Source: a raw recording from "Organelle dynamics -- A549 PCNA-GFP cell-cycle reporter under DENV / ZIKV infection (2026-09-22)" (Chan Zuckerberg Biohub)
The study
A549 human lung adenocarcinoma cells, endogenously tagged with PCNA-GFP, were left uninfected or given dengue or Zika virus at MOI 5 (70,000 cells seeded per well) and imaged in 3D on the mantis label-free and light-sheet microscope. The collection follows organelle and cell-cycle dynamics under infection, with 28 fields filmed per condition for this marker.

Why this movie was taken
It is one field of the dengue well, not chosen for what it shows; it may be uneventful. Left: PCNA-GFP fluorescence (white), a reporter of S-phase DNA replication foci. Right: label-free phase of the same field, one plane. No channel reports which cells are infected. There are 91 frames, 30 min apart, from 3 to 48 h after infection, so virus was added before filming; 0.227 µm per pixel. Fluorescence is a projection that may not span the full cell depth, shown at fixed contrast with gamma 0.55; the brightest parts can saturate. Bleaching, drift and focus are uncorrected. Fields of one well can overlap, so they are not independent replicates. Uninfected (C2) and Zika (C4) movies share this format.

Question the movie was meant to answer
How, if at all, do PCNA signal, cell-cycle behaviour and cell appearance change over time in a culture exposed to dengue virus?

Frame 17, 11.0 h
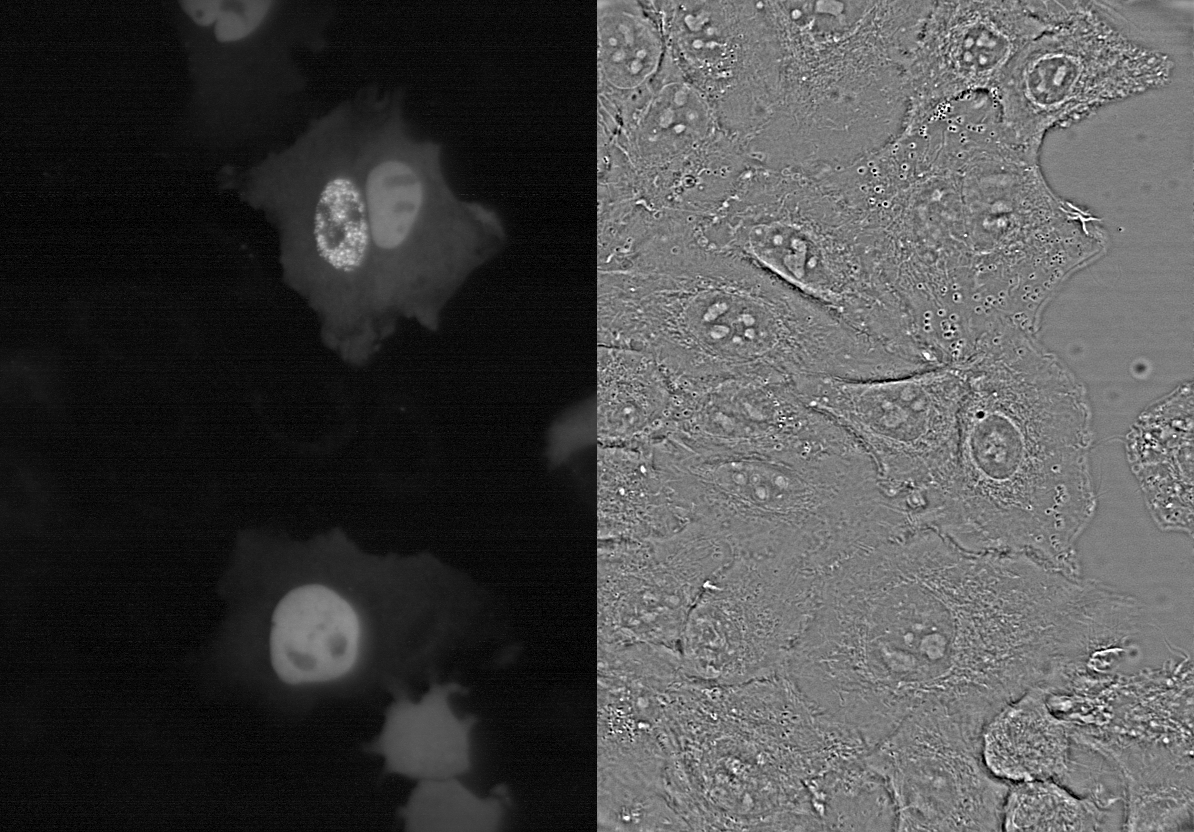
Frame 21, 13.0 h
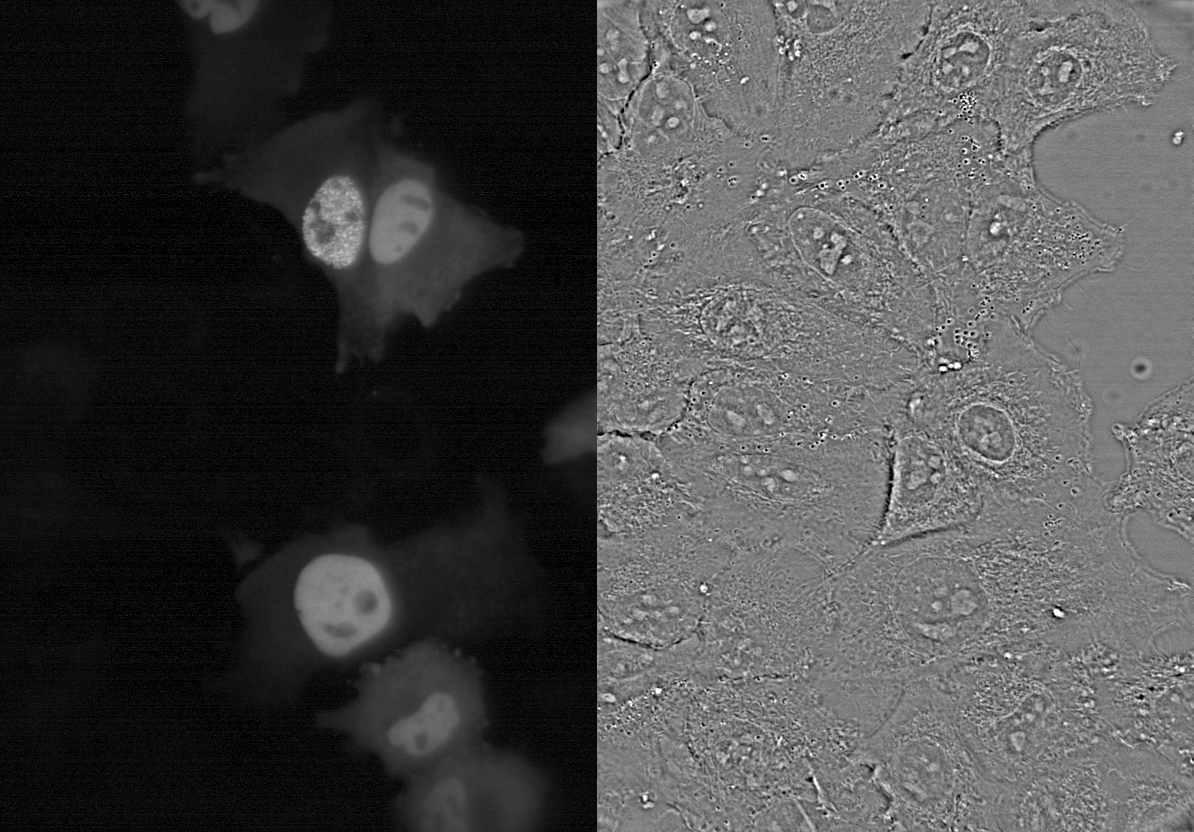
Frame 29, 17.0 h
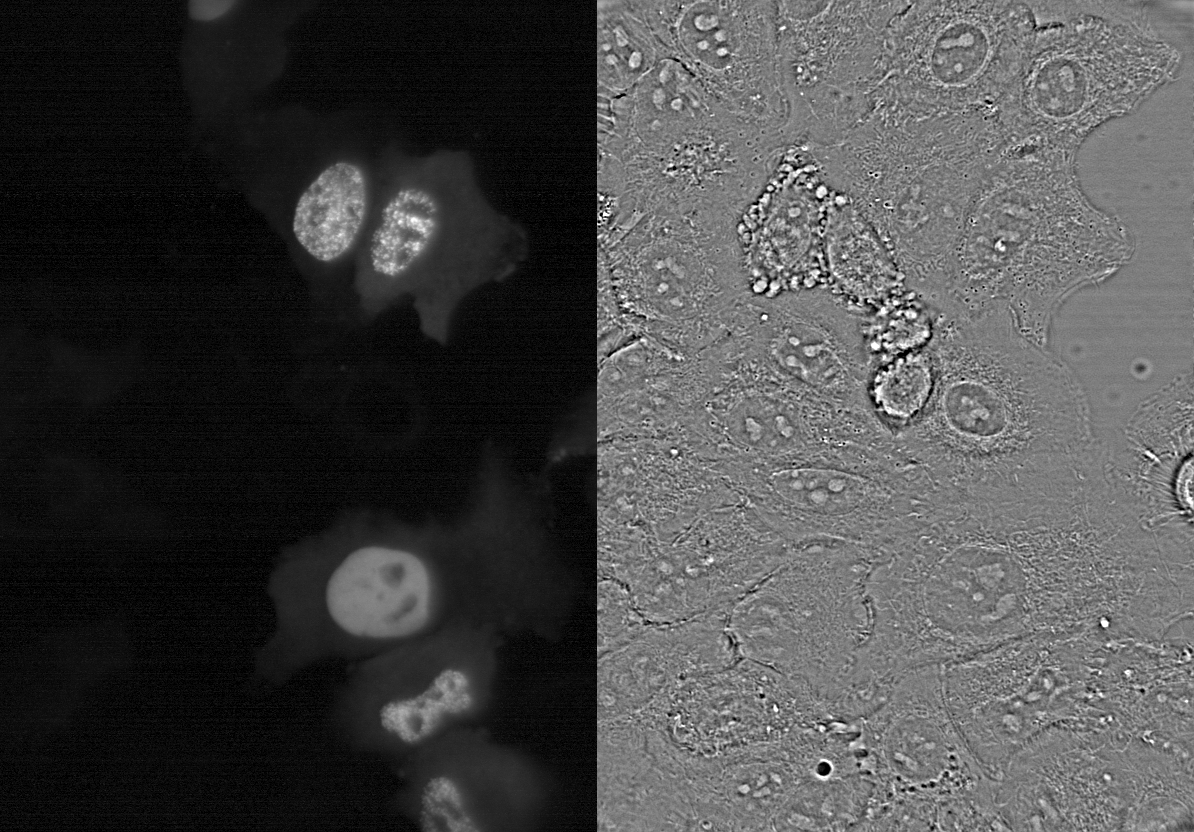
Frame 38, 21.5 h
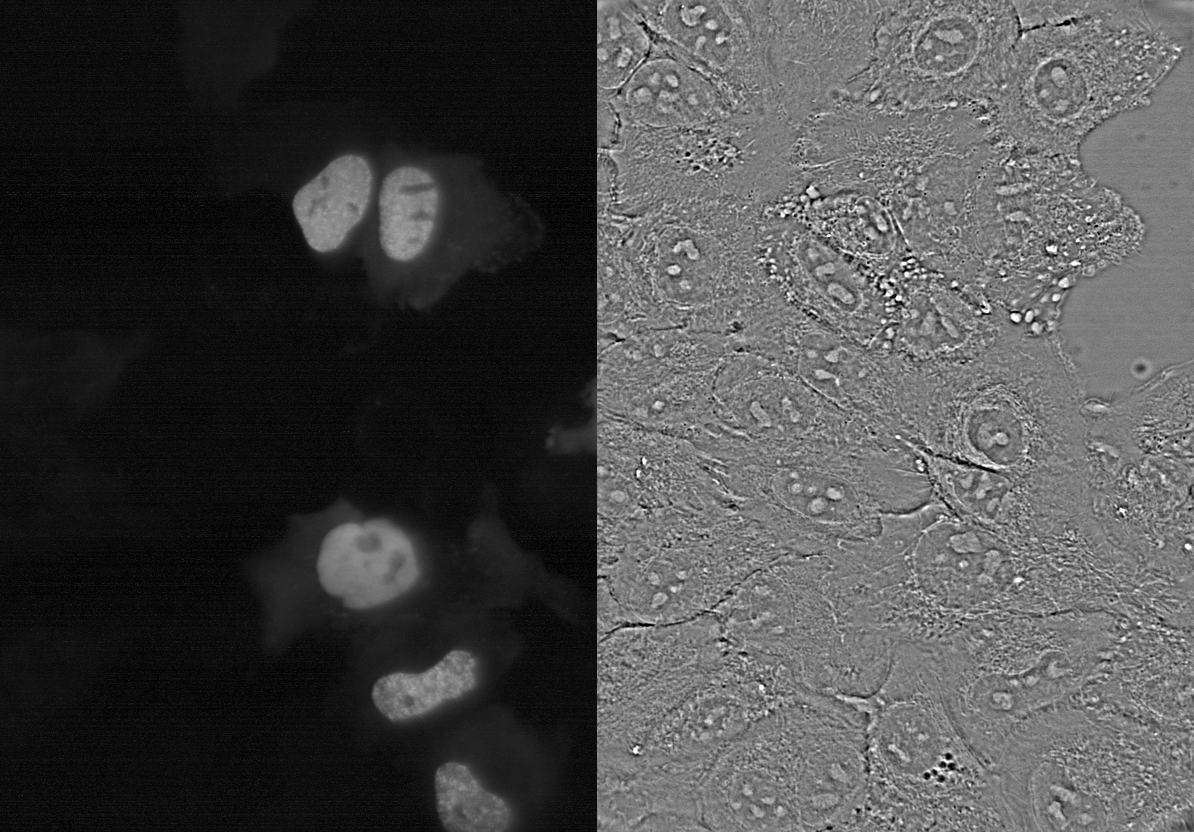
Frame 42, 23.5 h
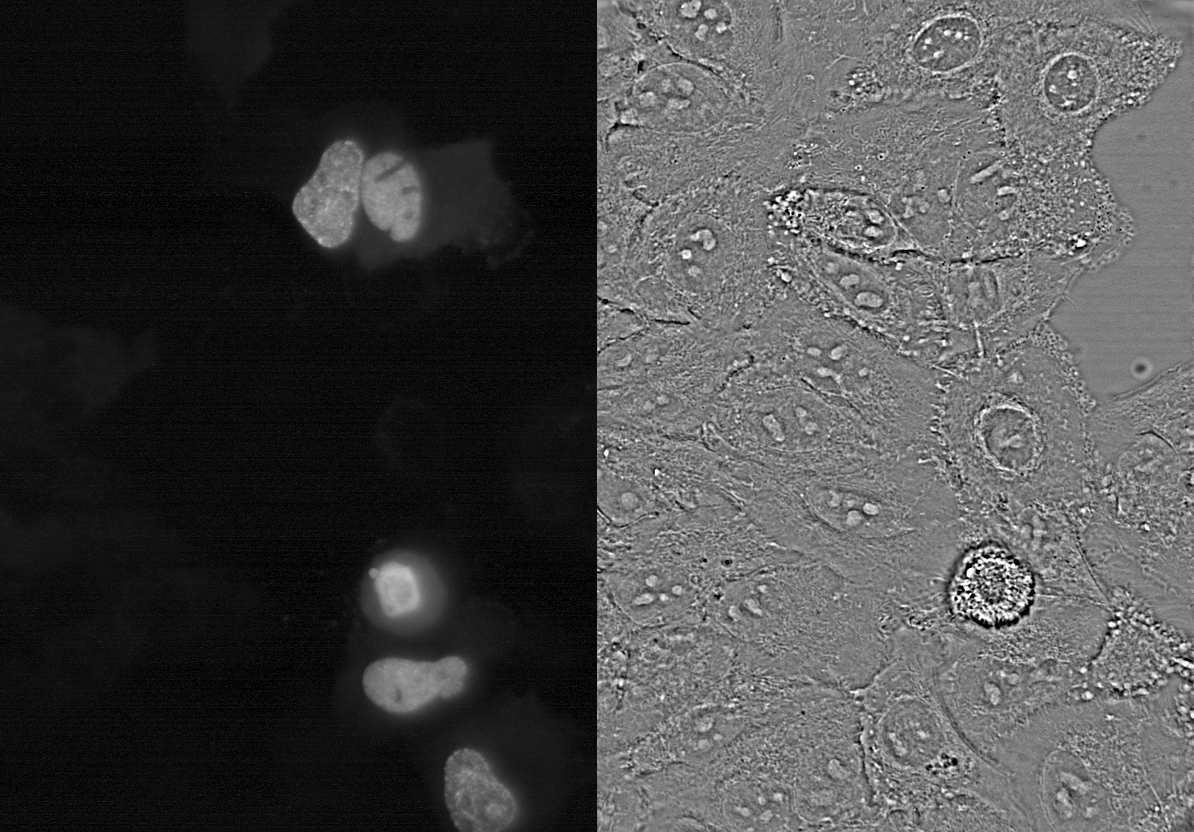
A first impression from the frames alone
Living nucleus goes from waisted to dumbbell to bead-like lobes over 37 h while keeping PCNA. Frames: the nucleus is waisted soon after mitosis, partly fills out in S phase, narrows to a dumbbell by 27-28.5 h and separates into several lobes plus a small apparently detached body by 34.5 h. It persists in a spread cell to 48 h. PCNA stays nuclear in the lobes, unlike the dead cells. Inference: envelopes seem sealed, so this could be progressive nuclear fragmentation without apoptosis, through lamina weakness, cytoskeletal squeezing or lasting chromatin bridges from the 11 h mitosis. The notes report lobed nuclei without virus, so it is not a dengue signature.

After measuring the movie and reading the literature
A living nucleus gradually reshapes into bead-like lobes
In one cell (1 of 7 well-tracked nuclei in this dengue-exposed field), a nucleus that had filled out after division slowly became a U-shaped chain of beads over the next day without dividing again or dying; what caused it, and whether the virus had any part, was not tested, and lobed nuclei also occur without virus.

Tests that would decide the cause (3D connection, lamin, viral antigen, caspase, cytoskeletal drugs) cannot be run on these movies. What follows is one nucleus in one cell.

The first reader's description holds. A PCNA-labelled cell divides at about 10.5-11 h and its upper daughter has an oval, soon waisted nucleus. Replication foci last from about 14.5 h to about 24 h, while the nucleus fills out. At 23.5-25 h solidity is 0.92-0.93. It then narrows to a dumbbell, buds at 31.5-34 h, shows an apparently separate teardrop body from 34.5 h, and ends at 48 h as a U-shaped chain, solidity 0.66. A second run and three thresholds agree. No second mitosis is seen, so this is interphase remodelling.

PCNA stays concentrated in the lobes, and the small body is about as bright as the rest. Yet the nuclear-to-cytoplasmic ratio falls from 15 to 6.7, so retention is strong but not constant, and sealed envelopes are only inferred. Detachment is unproven: the body has a pointed tip, and masks rejoin it to the nucleus in many frames. The projection may hide a bridge, and folding could account for part of the change. Dying neighbours look different, redistributing PCNA within a frame or two.

Specificity fails the test available. Lobed nuclei appear in both uninfected movies, one strongly. Tracks ending below solidity 0.85 number 3 of 28 in dengue, 0 of 22 uninfected and 2 of 6 in Zika, too few and unvalidated. One dengue nucleus in field 0024 becomes many-lobed by eye, and another in this field became bilobed before death, but neither gave a usable trace. The single uninfected lobed nucleus followed did not worsen (0.88 to 0.90).

My best account is slow deformation of a compliant nucleus by cytoskeletal, organelle or neighbour forces; a neighbouring nucleus abuts the lower notch. The early waist was never wholly lost, so mitotic shape memory may set where it narrows. A viral compartment is possible because concave nuclei are reported beside flavivirus viroplasms, but those are not beaded.

The record is silent on this. Interphase nuclear deformation and budding are known under paclitaxel and with blebbing. What remains new is a live, day-long record in one cell of a dengue-exposed culture; my literature search was limited. I call it a new case of a known kind.

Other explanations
1. Background A549 lobulation with no virus involvement (about 25%). For: in uninfected field 0140 one nucleus keeps lobes and buds for 45 h and a later one has an attached small body. Against: the one followed held solidity 0.88 to 0.90 over frames 17-66 (n = 1).
2. Shape memory from the 11 h mitosis, such as lobed reassembly or an unseen bridge (about 15%). For: waist within 1.5-2.5 h of division, and a notch near the right end is still visible in frame 42. Against: no bridge seen; solidity 0.92-0.93 before the new narrowing.
3. Squeezing by neighbours (a form of the best explanation). For: a low-PCNA neighbour nucleus abuts the lower-right notch at frames 48-58 and a corpse lies at the upper left from frame 42. Against: lobing continues on other sides until 48 h.
4. Early apoptosis (about 5%). Dying neighbours shrink and redistribute PCNA within 1-2 frames; this cell is still spread over 13 h after the first lobes. The falling nuclear/cytoplasmic ratio and the film ending at 48 h leave slow decline possible.
5. A single folded, connected nucleus seen in projection (about 5% as the whole explanation; connection of the lobes is otherwise unresolved). Overlapping cells are unlikely: all bodies arise from one outline and match in brightness.

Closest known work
Nearest: PMC8699624 (passages opened): Zika and dengue-2 form toroidal viroplasms; the nucleus is typically a concave 'bean' beside the viroplasm, with dengue slower. Same: virus family, perinuclear indentation, 24-48 h. Differs: fixed cells, beaning described for Zika, no beading or separate bodies in the passages read. What is left as new: a live record, in one cell of unknown infection state, of day-long beading in interphase.
PMC12863304 (passages opened): paclitaxel deforms interphase nuclei through SUN2 and lamin A/C; its multimicronuclei always followed division, but it cites Smith et al. 2021 for fragmentation independent of division, so the kind of event is known.
PMC3206950 (passages opened): interphase nuclear budding within minutes, coupled to cell blebbing, lamin B1-negative. Differs: here hours and large lobes.
PMC10766649 (passages opened): SUN2 needed for Zika-induced perinuclear cytoskeletal cages; no fragmentation in the passages read.
PMC9640912 (passages opened): live dengue ER reporter; no nuclear shape result in the passages read.
PMC7354628 (abstract only): dengue protease cleaves nucleoporins.
PMC13761373 (abstract only): nuclear blebs tracked live, typically within 12 h after mitosis.

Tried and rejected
Automatic tracking: tracks break and merge; 3 of 28 dengue, 0 of 22 uninfected and 2 of 6 Zika tracks ended below solidity 0.85, too few and too uneven for a rate, and the Zika tracks speak against dengue specificity. Seeded comparison traces for the upper-right main nucleus, both field 0024 nuclei, the field 0155 nucleus and the uninfected round nucleus jumped, merged or began on part of a nucleus, so their numbers are discarded; only the target and the uninfected lobed nucleus are used, its first frames also being a partial mask. An earlier version returned nothing.
Projection and display: the projection may not span the cell depth, so a bridge above or below could be missed and flattening could raise the area; it cannot by itself make a stepwise loss of convexity in one tracked nucleus, but folding or tilting could produce part of it. Gamma was inverted before measuring; size reduction blurs thin tethers. No averaging or frame excerpting was used in the shape trace: frames 18-91 were all segmented. Bleaching was not corrected, so absolute PCNA trends are uncertain. Envelope ruptures shorter than 30 min would be missed.

